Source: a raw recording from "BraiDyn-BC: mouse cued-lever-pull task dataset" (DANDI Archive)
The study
25 water-restricted, head-fixed mice learned over 15 sessions to pull a lever with the right forelimb within 1 s of a tone and hold it for a water drop, during wide-field calcium imaging of the dorsal cortex.

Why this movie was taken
It is one of many recordings collected to relate cortex-wide activity to movement and learning; this stretch was not chosen for its content. Male VGluT1-Cre::Ai162 mouse VG1-GC#116, awake, training day 13. GCaMP6s in excitatory neurons reports population calcium, not single cells, through the intact skull. Olfactory bulbs at top, visual cortex at bottom, left hemisphere on the left. Left panel: blue-excited fluorescence, fixed contrast. Right panel: blue minus violet dF/F against each pixel's 25th percentile in the clip, -3.7% (black) to +21.6% (white); some blood-flow signal may remain on vessels. Nine raw frames are averaged per frame (about 0.3 s), 0 to 59.4 s; no spatial scale. Tone at 3.9 s, water at 4.1 s; licks 4.0-8.1 and 12.6 s; lever pulled 4.0-9.5 s and in many other bouts without a tone, e.g. 12.5-13.6, 21.7-24.5, 37.1-39.5, 50.0-52.3 s.

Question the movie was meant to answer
Where and when does cortical activity change, if at all, around the tone, lever pulls, licking and other body movement?

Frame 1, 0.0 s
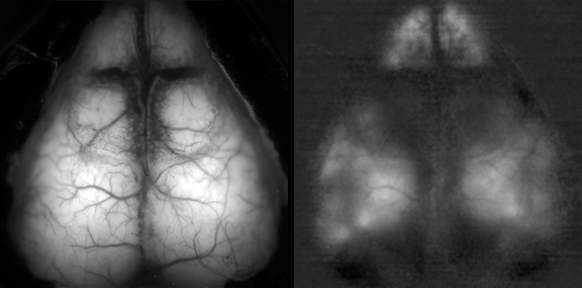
We are looking down on the dorsal cortex and olfactory bulbs of an awake mouse. Excitatory neurons carry GCaMP6s, which brightens when spiking and synaptic input raise intracellular calcium, so each pixel sums many cells and their neurites, blurred by the skull and slowed by the sensor's decay. In the bulbs the signal probably comes from mitral and tufted cells. Frontal motor areas help plan and drive forelimb and tongue movements, somatosensory cortex behind and lateral to them receives touch and body-position feedback, and retrosplenial and visual cortex lie farther back. The coming tone, pull and water reward test which areas are engaged, against a background of movements the mouse makes unprompted.

Nearly four seconds before the tone, the cortex is already active, during a brief uncued lever pull logged at 0.1-0.5 s. Both hemispheres show raised dF/F, about 11% at its core, in a broad, roughly mirror-image territory over the limb and trunk somatosensory region, extending laterally toward barrel cortex, with small hot spots at its posterior-lateral edge. Frontal motor, midline retrosplenial and most visual cortex stay near baseline. This pattern probably reflects the pull and the body movement or whisking around it, although arousal could contribute. The bulbs are patchily elevated too, perhaps from sniffing. Dark lines crossing the active patches are surface vessels.

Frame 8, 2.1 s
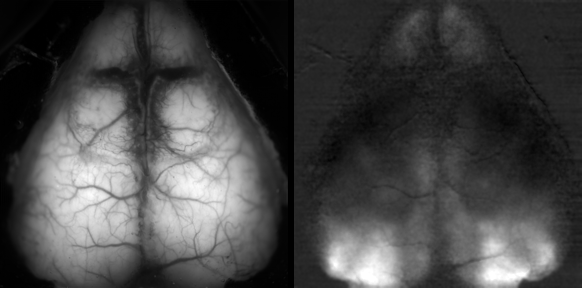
Excitatory activity moves from somatosensory to visual cortex, all before the tone. The limb and trunk territory fades mostly between 0.6 and 1.2 s, leaving a weak core by 1.8 s. The loss is roughly as fast as GCaMP6s can decay and follows the release of a brief uncued pull logged at 0.1-0.5 s, so the drive probably ended with that movement. The olfactory bulbs dim over the same period, which would fit less vigorous sniffing.

Visual cortex rises weakly from about 0.6 s to a small peak at 1.2 s and sags, then within about 0.3 s, at 2.1 s, both sides brighten strongly. Retrosplenial cortex and a midline strip reaching toward medial motor cortex rise modestly with it, as expected of areas strongly interconnected with visual cortex. Frontal and lateral regions stay low, arguing against a brain-wide arousal surge. A change in light, an eye movement or a spontaneous visual-network event could each explain this; blood flow alone is usually slower, and the surge is just as sharp in the fluorescence before blood-flow correction. No lick is logged yet.

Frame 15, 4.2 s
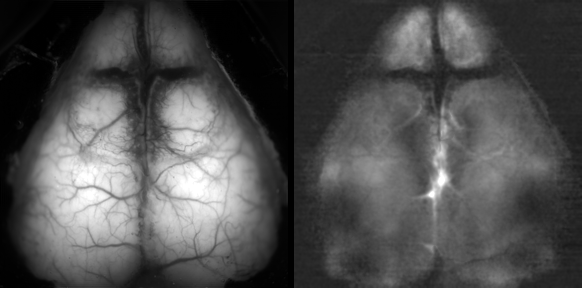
Cortical activity switches from a visual-dominated pattern to broad sensorimotor engagement as the trial begins. Visual cortex fades, surges again at 3.0 s and is already falling by 3.6 s, so its decline starts before the tone. Meanwhile the lateral sensorimotor cortex stays unusually quiet, below its baseline, as if the mouse were relatively still.

At 3.9 s, in the 0.3-s frame that takes in the tone and pull onset, that territory recovers on both sides, and by 4.2 s frontal and somatosensory cortex are clearly raised, with a brighter lateral patch that is probably orofacial cortex. The bulbs, climbing since about 2.7 s, jump too, perhaps with sniffing. Tone, licking, pulling and water fall within about 0.2 s, too close to separate here, but the bilateral spread argues against a purely right-forelimb signal.

The intense midline signal follows the sagittal sinus and its joining veins, so it is mainly vascular. These veins brighten by up to about 28% even before blood-flow correction; since blood absorbs the light, they are probably losing blood rather than filling. The onset is too fast for ordinary neurovascular coupling. As the body tenses, raised pressure may squeeze the veins, since even small movements can raise intracranial pressure (PMC8802326). In-plane brain shift is negligible here, though movement in depth remains possible.

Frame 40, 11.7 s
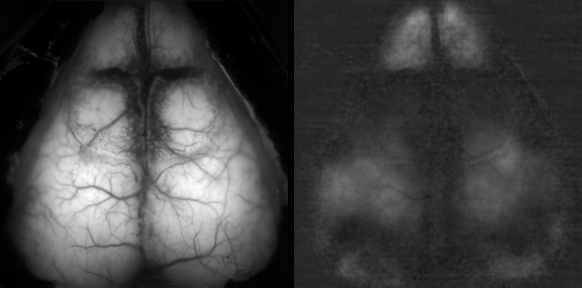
The cortex splits the trial into two components with different end times. Through 8.4 s, covering the licking period, anterolateral frontal cortex and the lateral, probably orofacial, cortex stay raised on both sides. Frontal activity halves by 9.3 s, after the last lick at 8.1 s, while lateral cortex lags and falls mostly between 9.9 and 10.8 s. Tongue and jaw commands could explain the first, with face feedback or other movement prolonging the second.

Limb and trunk somatosensory cortex holds a plateau near 11% through the pull, strengthens again from 8.7 s and peaks at 9.6-9.9 s, just as the lever is released at 9.5 s, spreading toward barrel cortex on the right. It then fades and is weak by 11.7 s. The load sensor shows strong body movement throughout 4-10 s and almost none in 10-12 s, so continued movement probably sustained the plateau, and release or a posture change the final peak. Blood-flow correction enlarges that peak, which is about 12% before correction and 19% after. The right hemisphere matches or slightly exceeds the left, so this is not a purely right-forelimb signal.

Visual cortex dips slightly below baseline during licking and recovers by 9.6 s, perhaps through suppression, though imperfect blood-flow correction could contribute. The bulbs fluctuate, dim to 7.8 s, then peak at 9.0 s, possibly as sniffing resumes. The midline vascular signal is gone by 6.6 s, confirming it was transient.

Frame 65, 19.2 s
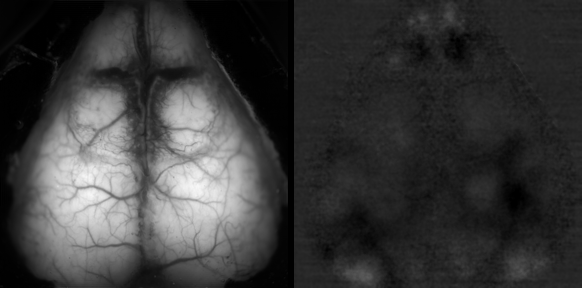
A lever pull made without a tone recruits much the same sensorimotor network as the trial, so neither cue nor reward is needed. During the 12.5-13.6 s pull, peaking at 12.9 s just after a single lick, limb and trunk somatosensory cortex is strongly raised on both sides, with weaker frontal and lateral activity. By 14.1 s only medial patches remain, probably hindlimb or trunk cortex, as movement feedback ends.

Visual cortex then surges on both sides at 15.6 s, with small paired patches beside the midline, while lateral cortex falls below baseline. This repeats the earlier sensorimotor-to-visual sequence; the trigger is unknown, although another pull begins a second later. During that pull, 16.6-18.0 s, limb and trunk cortex rises again on both sides, about half as strongly, at 17.1-17.4 s. Visual activity drops below baseline by 18.0 s, and most of the cortex is quiet at 19.2 s.

The midline vascular signal flashes at 12.6 and 16.8 s, within about 0.3 s of each pull's onset, and is the stronger of the two by far at 12.6 s. This ties it to movement rather than to cortical activity, which is still weak at 16.8 s. The bulbs are bright at 14.1 and again through 17.1-18.3 s, outlasting the cortical response each time, so their drive, perhaps sniffing, is partly independent.

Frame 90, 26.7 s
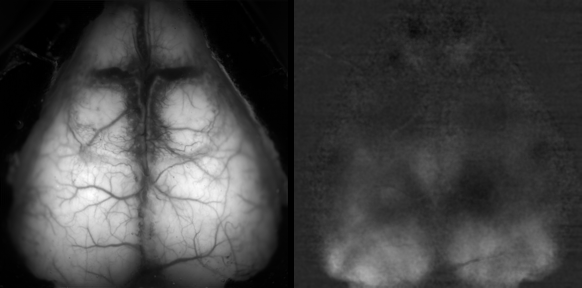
Excitatory neurons in sensorimotor cortex fire strongly as an uncued pull is initiated, but do not stay active through it. From 19.8 s, before the lever moves, paired lateral patches, probably barrel cortex, are already raised, which would fit whisking; a small left visual patch is active too. Limb, trunk and barrel cortex then brighten on both sides from 20.7 s, along with brief lever movements logged at 20.6 and 21.1-21.4 s, and peak by 21.6 s as the long pull begins at 21.7 s, with weaker frontal activity. By 22.8 s most of it has gone although the lever stays pulled until 24.5 s. The load sensor records almost no body movement in 22-24 s, so limb cortex follows movement rather than holding.

After a weaker, diffuse cortical elevation at 24.3-24.6 s, around release, visual cortex surges at 26.4 s and is still raised at 26.7 s with a midline patch, probably retrosplenial or medial motor, while right limb cortex dips. The cause remains open; a light change, eye movement or internal event could each do it. The bulbs brighten with the cortex at 21.6 s but largely without it at 25.5 s, again suggesting separate, perhaps sniff-related, drive.

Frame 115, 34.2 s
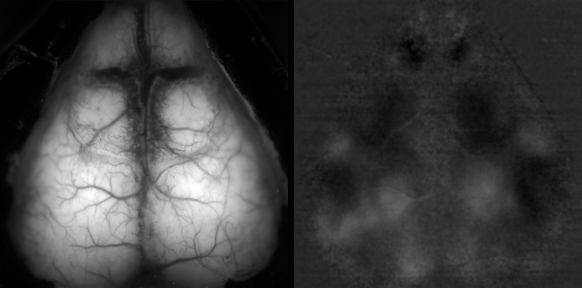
Excitatory activity switches between somatosensory, frontal and posterior networks within seconds, with no tone or lick logged. The visual surge gives way during a pull at 27.0-28.4 s to limb, trunk and lateral somatosensory activity on both sides, preceded by a brief midline vascular flash at 27.0 s, with bright bulbs and visual cortex below baseline. By 29.1 s most of it has faded.

From 29.7 s retrosplenial cortex and a right visual patch rise, and at 30.0-30.6 s anterolateral frontal cortex joins strongly on both sides while limb somatosensory cortex stays comparatively low. At 30.9 s visual cortex then surges to about 19% on both sides, one of the strongest events so far, with retrosplenial and medial motor cortex, as frontal activity collapses. Long-range frontal-posterior coupling could produce this sequence. Frontal activity without licks means my earlier tongue-and-jaw reading cannot be its only explanation; a pull at 31.3-31.8 s follows, so preparation is possible. During it limb cortex responds only modestly while the low bulbs brighten.

At 33.0 s most cortex is quiet except one left visual patch, another one-sided visual event. Paired limb or trunk patches return with a pull at 33.1-33.7 s and remain at 34.2 s beside small lateral, probably orofacial, patches.

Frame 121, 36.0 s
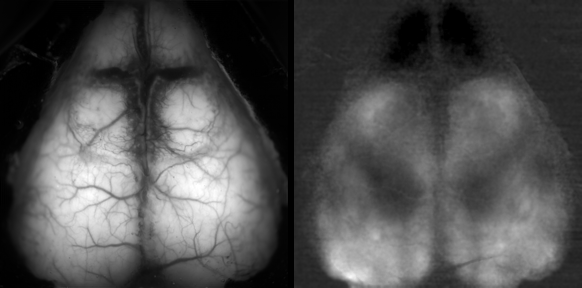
Excitatory neurons across most of the dorsal cortex activate almost together, after a quiet spell and about a second before the pull listed at 37.1 s. The small limb or trunk and lateral patches fade by 34.8 s, and at 35.1 s much of posterior and lateral cortex is below baseline. Anterolateral frontal cortex then builds on both sides, clearly by 35.7 s, while a left posterior visual patch grows with no right counterpart.

Within the next 0.3 s, visual, retrosplenial, medial motor and lateral cortex all brighten, but limb and trunk somatosensory cortex stays comparatively low. That sparing argues against a movement bout, and the load sensor shows little body movement in 34-36 s. Frontal and posterior areas follow one another as at 30.0-30.9 s, now with stronger frontal and lateral activity but a weaker visual peak. A spontaneous synchronous event in quiet wakefulness, or arousal before the pull, could explain it; the midline sinus stays dark, so the earlier vascular transient is not the source.

The bulbs sink far below baseline by 35.1 s and remain low, probably from weak or slow sniffing, which favours quiet wakefulness.

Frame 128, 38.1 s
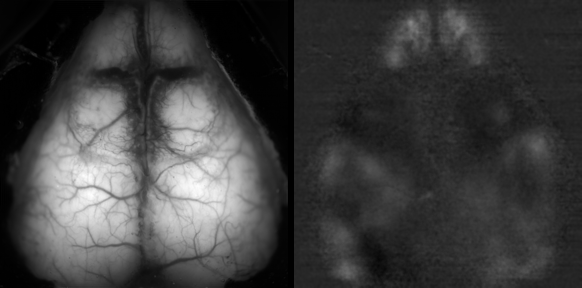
Excitatory activity moves from posterior to frontal cortex before the pull, then to somatosensory cortex once it begins. By 36.3 s visual and retrosplenial cortex are fading while anterolateral frontal cortex reaches about 12% on both sides. It stays strong at 36.6 s, with limb cortex still low, so I would now give pull preparation more weight than at 36.0 s. The 30.0-30.6 s frontal rise also preceded a pull by about a second. But several uncued pulls, such as those at 27.0 and 33.1 s, had no such rise, so it is not needed to start one, and a spontaneous event remains possible.

The midline vascular signal starts at 36.9 s, in the frame that takes in pull onset, and peaks at 37.2 s as the frontal peaks dissolve into a diffuse elevation. Its tie to movement onset fits body tensing that squeezes blood from the veins, which may also inflate the diffuse rise. Limb and trunk cortex then brightens bilaterally at 37.5-37.8 s, probably from movement feedback, and largely fades by 38.1 s although the pull lasts until 39.5 s, again favouring movement over holding.

The bulbs rebound from their deep low by 37.2 s and stay bright, probably as sniffing resumes. A left posterolateral visual patch persists.

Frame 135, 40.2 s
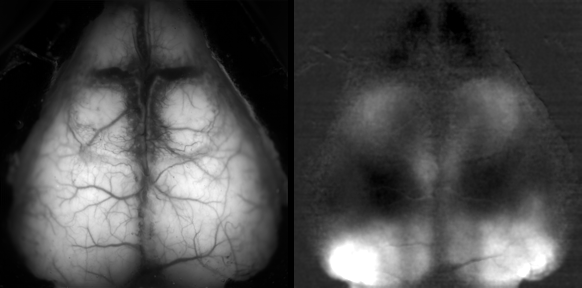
Excitatory neurons return to the frontal-posterior pattern while the lever is still held, as limb cortex falls silent. Residual limb and trunk activity is gone by 38.7 s, when both limb territories dip below baseline and visual cortex surges, much more strongly on the left, where the patch had persisted. This comes before release at 39.5 s, and the load sensor shows very little body movement in 38-40 s, so the end of active movement seems to matter more than the lever.

Anterolateral frontal cortex rises on both sides at 39.0 s as visual activity falls. After partial fading by 39.9 s, visual cortex surges to nearly 20% on both sides at 40.2 s, just after release, with retrosplenial cortex and paired medial motor strips. The sinus between them stays dark, so these strips are probably neuronal. Limb cortex is low by comparison, but by now the dip below baseline appears only after blood-flow correction.

The bulbs drop below baseline from 39.0 s, as at 30.6 and 35.7 s, probably with weaker sniffing. This recurrence during holding favours a still, alert state and weakens my pull-preparation reading, although a brief pull at 40.8 s follows the second rise.

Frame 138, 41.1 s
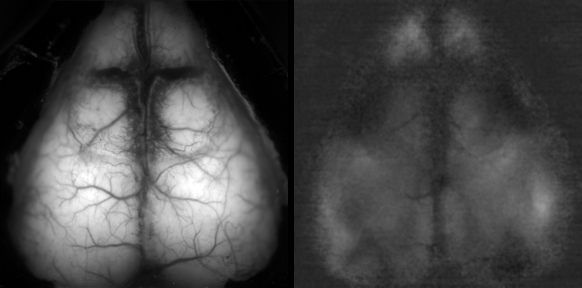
Excitatory neurons leave the frontal-posterior pattern and shift to weak, widespread somatosensory activity as a brief pull is made at 40.8-41.2 s. Visual cortex loses about half of its surge within 0.3 s, fast enough that its drive probably stopped abruptly. Anterolateral frontal cortex and the limb territories hold their raised and suppressed states through 40.5 s, then both relax toward baseline by 40.8 s, so the network does not switch off all at once.

By 41.1 s limb cortex is modestly raised on both sides, far-lateral frontal cortex is below baseline, and lateral cortex has brightened, most on the right. That patch may be posterior barrel cortex, but lies near auditory cortex, so whisking or a sound could each explain it. The limb response is about half that of the longer pulls, and no midline vascular flash accompanies it, as expected of a small movement.

The bulbs stay low at 40.5 s, begin recovering by 40.8 s and are clearly raised at 41.1 s. Since the visual decline precedes this, renewed sniffing probably did not trigger the switch; a shared change in behavioural state could drive both.

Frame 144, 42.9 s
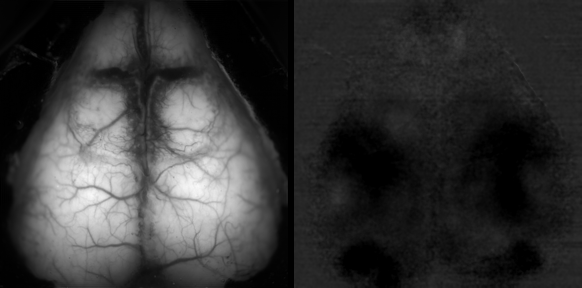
Excitatory neurons repeat the somatosensory-to-visual sequence, then most of the posterior and lateral cortex falls silent. The weak limb activity persists at 41.4 s and fades by 41.7 s, after the brief pull ended at 41.2 s, while the right lateral patch weakens more slowly. Anterolateral frontal cortex meanwhile sinks well below baseline.

Visual cortex then surges within 0.3 s, at 42.0 s, far more strongly on the right, and collapses below baseline on both sides by 42.9 s. The 38.7 s surge favoured the left, so this swap argues against a uniform light change; an eye movement or spontaneous event is likelier. Frontal cortex stays suppressed at the peak, so visual surges do not require the frontal-posterior pattern.

By 42.9 s frontal cortex has recovered toward baseline while limb and barrel territories look deeply low. The load sensor is at its quietest in 42-44 s, so reduced sensory drive or synchronized quiet is plausible. In limb cortex, however, most of the dip comes from the blood-flow correction: the uncorrected signal is only slightly low. The bulbs stay raised through the surge and dim by 42.6 s, so weak sniffing is not a prerequisite for visual activation.

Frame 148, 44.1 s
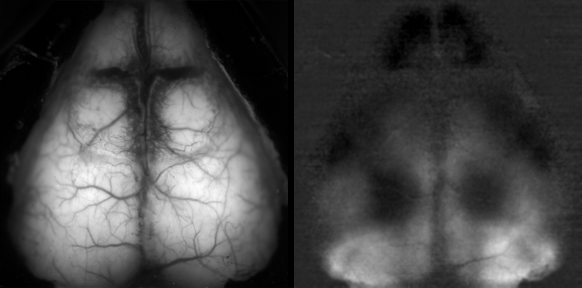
Excitatory neurons climb out of the widespread quiet from the midline outward. Retrosplenial cortex begins rising on both sides at 43.2 s and is clear by 43.5 s, while most of visual cortex is still low apart from a small left posterior-edge patch. Visual cortex then brightens bilaterally at 43.8 s and surges by 44.1 s, joined by medial motor and posterior-lateral cortex. Retrosplenial cortex also rose early from 29.7 s, about a second before the 30.9 s surge, but rose with visual cortex at others, such as 36.0 s. A repeated lead makes a purely retinal trigger less likely for these events and favours internal generation, although an eye movement remains possible. The sinus stays dark between the active strips, so these are probably neuronal.

The suppressed territory shrinks to a compact limb and trunk core on each side, with lateral, probably orofacial, cortex also low, consistent with little movement feedback; the load sensor is almost silent in 42-44 s. Anterolateral frontal cortex does not peak, so this is only a partial frontal-posterior pattern.

The bulbs start falling at 43.5 s and are deeply low from 43.8 s, probably as sniffing weakens, again favouring stillness.

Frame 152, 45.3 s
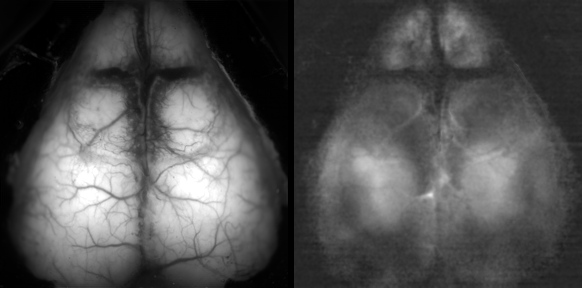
Excitatory neurons switch from the posterior pattern to limb and trunk somatosensory activity as stillness gives way to movement: a pull without a tone begins at 44.6 s, and the load sensor records strong body movement in 44-46 s. Visual cortex loses most of its surge by 44.4 s, while retrosplenial cortex fades more slowly and both limb territories are still low. These rise diffusely on both sides by 44.7 s. The left brightens more at 45.0 s, mainly in its anterior, forelimb part, and the right nearly matches it by 45.3 s. The left lead could reflect right-forelimb use, but the quick bilateral spread favours a broader body movement. No lick is listed.

The midline vascular signal begins at 44.4 s, in the frame that takes in pull onset, sharpest where a left-sided vein joins the sinus, and strengthens to 45.3 s. Because it starts before the limb activation, that activation cannot have triggered it through blood flow. The vein itself brightens before any correction, so squeezing out of blood as the body tenses fits best.

The bulbs stay deeply low at 44.4 s, partly recover at 44.7 s and are raised by 45.0 s, probably as sniffing resumes alongside the movement.

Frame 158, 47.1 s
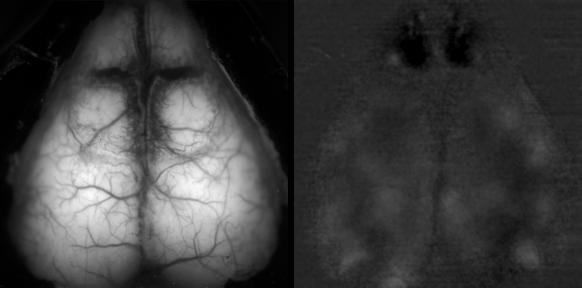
Excitatory neurons sustain the limb and trunk response for about a second, then fall quiet as the movement bout ends; the pull is released at 46.1 s. Both territories stay bright through 46.2 s, but the right becomes stronger from 45.9 s, so the earlier left lead gives little support to a right-forelimb signal. Activity also spreads to anterior-lateral, probably orofacial, cortex and a left posterolateral patch, while a left lateral area between them, probably part of barrel cortex, stays comparatively low. Face movement may have joined the body movement, though no licks are listed.

Limb activity weakens from 46.5 s, about halves by 46.8 s and is mostly gone by 47.1 s, leaving faint paired posterolateral patches and a small patch at the left posterior visual edge, without a full visual surge. Unlike in the 21.7 and 37.1 s pulls, the response lasts until release, but here the body kept moving strongly while the lever was held. The midline vascular signal fades by 45.9 s, well before the cortex.

The bulbs keep brightening to about 46.2-46.5 s, then plunge, unevenly at 46.8 s and deeply by 47.1 s. Their drive probably stopped abruptly as sniffing weakened, perhaps with added local inhibition.

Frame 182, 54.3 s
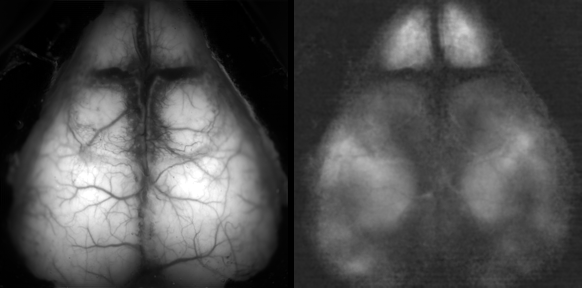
Excitatory neurons in sensorimotor cortex again respond to an uncued pull but fade while the lever is held. With the 50.0-52.3 s pull, limb, trunk and barrel cortex rise on both sides from its onset and stay bright at 50.7 s, with only weak frontal activity. By 51.9 s most of this is gone, leaving a residue on the left and a small right hindlimb or trunk patch. The load sensor falls from strong to weak movement between 50-52 and 52-54 s, supporting movement rather than holding as the main drive.

Just after release, at 52.5 s, visual cortex surges within one frame, far more strongly on the right, while limb and midline cortex are below baseline. At 53.1 s anterolateral frontal and lateral cortex peak on both sides as the visual surge fades, another posterior-to-frontal sequence. By 54.3 s frontal activity has weakened and limb, trunk and lateral cortex are bright, during an uncued pull that began at 53.9 s. This fits preparation followed by movement, although one example cannot show it.

The bulbs go from deeply low at 48.3 s to bright at 50.7 s, fall, then brighten again at 54.3 s, probably as sniffing accompanies each movement. They are only near baseline during the frontal peak, weakening its link to stillness.

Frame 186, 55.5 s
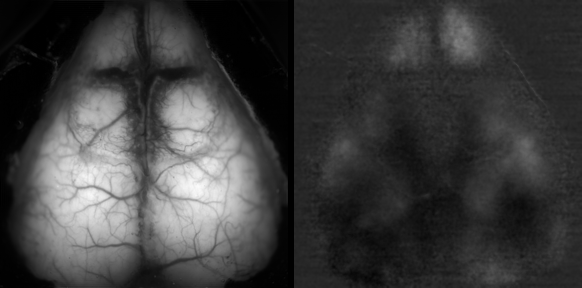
Excitatory neurons in somatosensory cortex hold the response briefly, then shut down region by region as a short movement ends; the pull is released at 54.8 s. Limb, trunk and lateral activity stays bright on both sides through 54.6 s and drops most steeply between 54.9 and 55.5 s, compatible with abrupt loss of drive. The area lateral and posterior to the limb territory, probably barrel cortex, falls first and is at or below baseline by 55.2 s, leaving an arc of limb and trunk activity. By 55.5 s the strongest remnants are paired anterior-lateral, probably orofacial, patches, so whisker-related drive may have stopped before face-related drive, although no licks are listed.

Medial frontal cortex and much of visual cortex also sink below baseline. The left posterolateral patch disappears as a weak right posterior visual patch emerges, not yet a surge.

The bulbs fade from 54.9 s, faster on the left. Weaker sniffing could explain the overall fall, while the asymmetry suggests unequal nostril airflow or local bulb processing.

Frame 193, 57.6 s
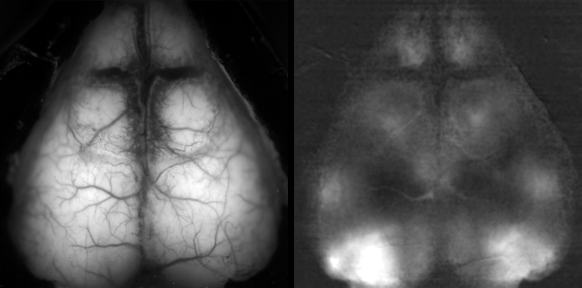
Excitatory neurons pass from post-movement quiet into the frontal-posterior pattern, and the visual response builds in two steps. By 55.8 s nearly all limb and orofacial activity is gone, and limb and barrel cortex then stay low; the load sensor shows little body movement in 56-58 s. The right posterior visual patch grows, the left joins by 56.1 s with weak paired anterolateral frontal patches, and retrosplenial and medial motor strips are clear by 57.0 s beside a dark sinus. Only then does visual cortex surge within 0.3 s, more strongly on the left. The slow ramp suggests internal recruitment; an eye movement could have added the abrupt step.

By 57.6 s visual cortex is still intense, frontal activity has moved medially, and paired posterior-lateral patches, perhaps barrel or auditory cortex, have appeared. The bulbs dip at 56.7-57.3 s, then recover, probably with sniffing. The left vein brightens where it joins the sinus, as at 44.4 s, in the frame that takes in the onset of an uncued pull at 57.8 s; limb cortex has not yet activated. The surge thus again comes out of stillness just before movement.

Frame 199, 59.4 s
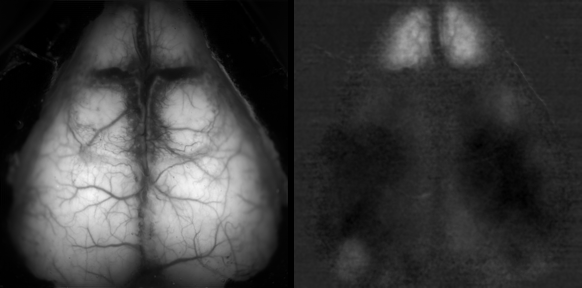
Excitatory neurons leave the posterior pattern for a short somatosensory response during an uncued pull at 57.8-58.4 s, then most of the cortex falls quiet. At 57.9 s visual cortex begins to fade, while the sinus and its joining veins flash over a diffuse cortical rise. Limb and trunk cortex stands out on both sides by 58.2 s, so the venous brightening at 57.6 s did precede activation, as at 36.9 and 44.4 s. Body tensing that squeezes blood from the veins, then movement feedback, would explain this order. The limb response, about 8%, is similar to that of the 37.1 and 50.0 s pulls, and the load sensor confirms substantial body movement.

Limb activity fades by 58.8 s and sinks below baseline by 59.4 s, most deeply on the right, probably as sensory drive stops; a last brief lever touch at 59.1 s draws no visible limb response. A left posterolateral visual patch outlasts its right counterpart, so the two sides do not switch off together.

The bulbs brighten to about 58.5 s and lose roughly a third of their signal, staying bright while the cortex is silent. Sniffing probably outlasts the movement, so it does not reliably mark cortical engagement.

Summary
Excitatory neurons in this awake mouse's dorsal cortex switch among a few largely bilateral network states, mostly lasting up to a few seconds. In one, limb, trunk and lateral somatosensory cortex activate, probably from movement feedback: during a brief pull at 0 s, through the trial (4.2-9.9 s), and with uncued pulls around 12.9, 17.4, 21.6, 27.6, 37.5, 45.3, 50.7, 54.3 and 58.2 s, more weakly at 31.8, 33.6 and 41.1 s. Outside the trial these responses usually fade within one or two seconds, as body movement ends.

In another, visual cortex surges, often with retrosplenial and medial motor cortex, while limb cortex is quiet or low (2.1-3.3, 15.6, 26.4, 30.9, 38.7, 44.1 s). Anterolateral frontal cortex sometimes joins or takes turns with it, as at 30.0-30.9, 36.0-36.6, 40.2 and 52.5-53.1 s; the cause is unknown, perhaps alert stillness or preparation. Between states much of the cortex falls quiet (47.1, 59.4 s). The olfactory bulbs, probably following sniffing, brighten with most movement bouts but keep a partly independent rhythm: dark at 40.2 s, bright at 59.4 s while cortex is silent.

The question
Partly answered. Cortical activity clearly changes: frontal and somatosensory cortex rise on both sides at 3.9-4.2 s, but tone, pull, licks and water fall too close together to separate. Frontal activity halves between 8.4 and 9.3 s, after the last lick at 8.1 s, while limb cortex peaks at 9.6-9.9 s, at lever release; frontal activity also occurs without licks. Every pull bout except the shortest touches (14.5, 59.1 s) is accompanied by bilateral limb-cortex activity. Limb activity follows the load sensor's body movement. It faded before release at 22.8, 38.1 and 51.9 s as movement stopped, but lasted through the trial and the 44.6 s pull, when movement continued. Movement therefore matters more than holding; no body video shows which parts moved. One rewarded trial cannot isolate tone or reward responses.

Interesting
1. Visual cortex surges come out of low limb activity and, in this minute, cluster in the 1.5 s before pulls (mean peak about 10%, against 6% for shifted pull times). The link was not reliable in another session of this mouse, and at rest surges occurred without pulls, so a pull is not required. They favour the left at 38.7 s and the right at 42.0 and 52.5 s, and retrosplenial cortex led at 29.7 and 43.2 s. Internal events, eye movements or preparation could drive this; upcoming self-initiated pulls can be decoded from cortex-wide activity (PMC9671502). Moderately sure that uniform light changes do not. Pupil tracking, recording in darkness and retrosplenial silencing would test it.

2. Limb cortex goes low during the frontal-posterior pattern. It dips below baseline at 39.0 s even before blood-flow correction, but at 40.2 s the dip appears only after correction. It could mean lost sensory drive or active inhibition; fairly sure of the relative sparing, unsure of true suppression. Imaging inhibitory neurons, with body video and separate haemodynamic channels, would help.

3. Midline veins flash at the onset of pulls with vigorous body movement (3.9-4.2, 12.6, 37.2, 44.4-45.3, 57.6-57.9 s), sometimes before limb activation. They brighten 23-30% in the uncorrected fluorescence with no measurable in-plane shift, so they are probably losing blood, not filling. Body tensing that raises pressure around the brain could squeeze them; movement in depth is an alternative. Fairly sure it is not a response to limb activation. Reflectance imaging, muscle recordings and a calcium-insensitive fluorophore would distinguish these.

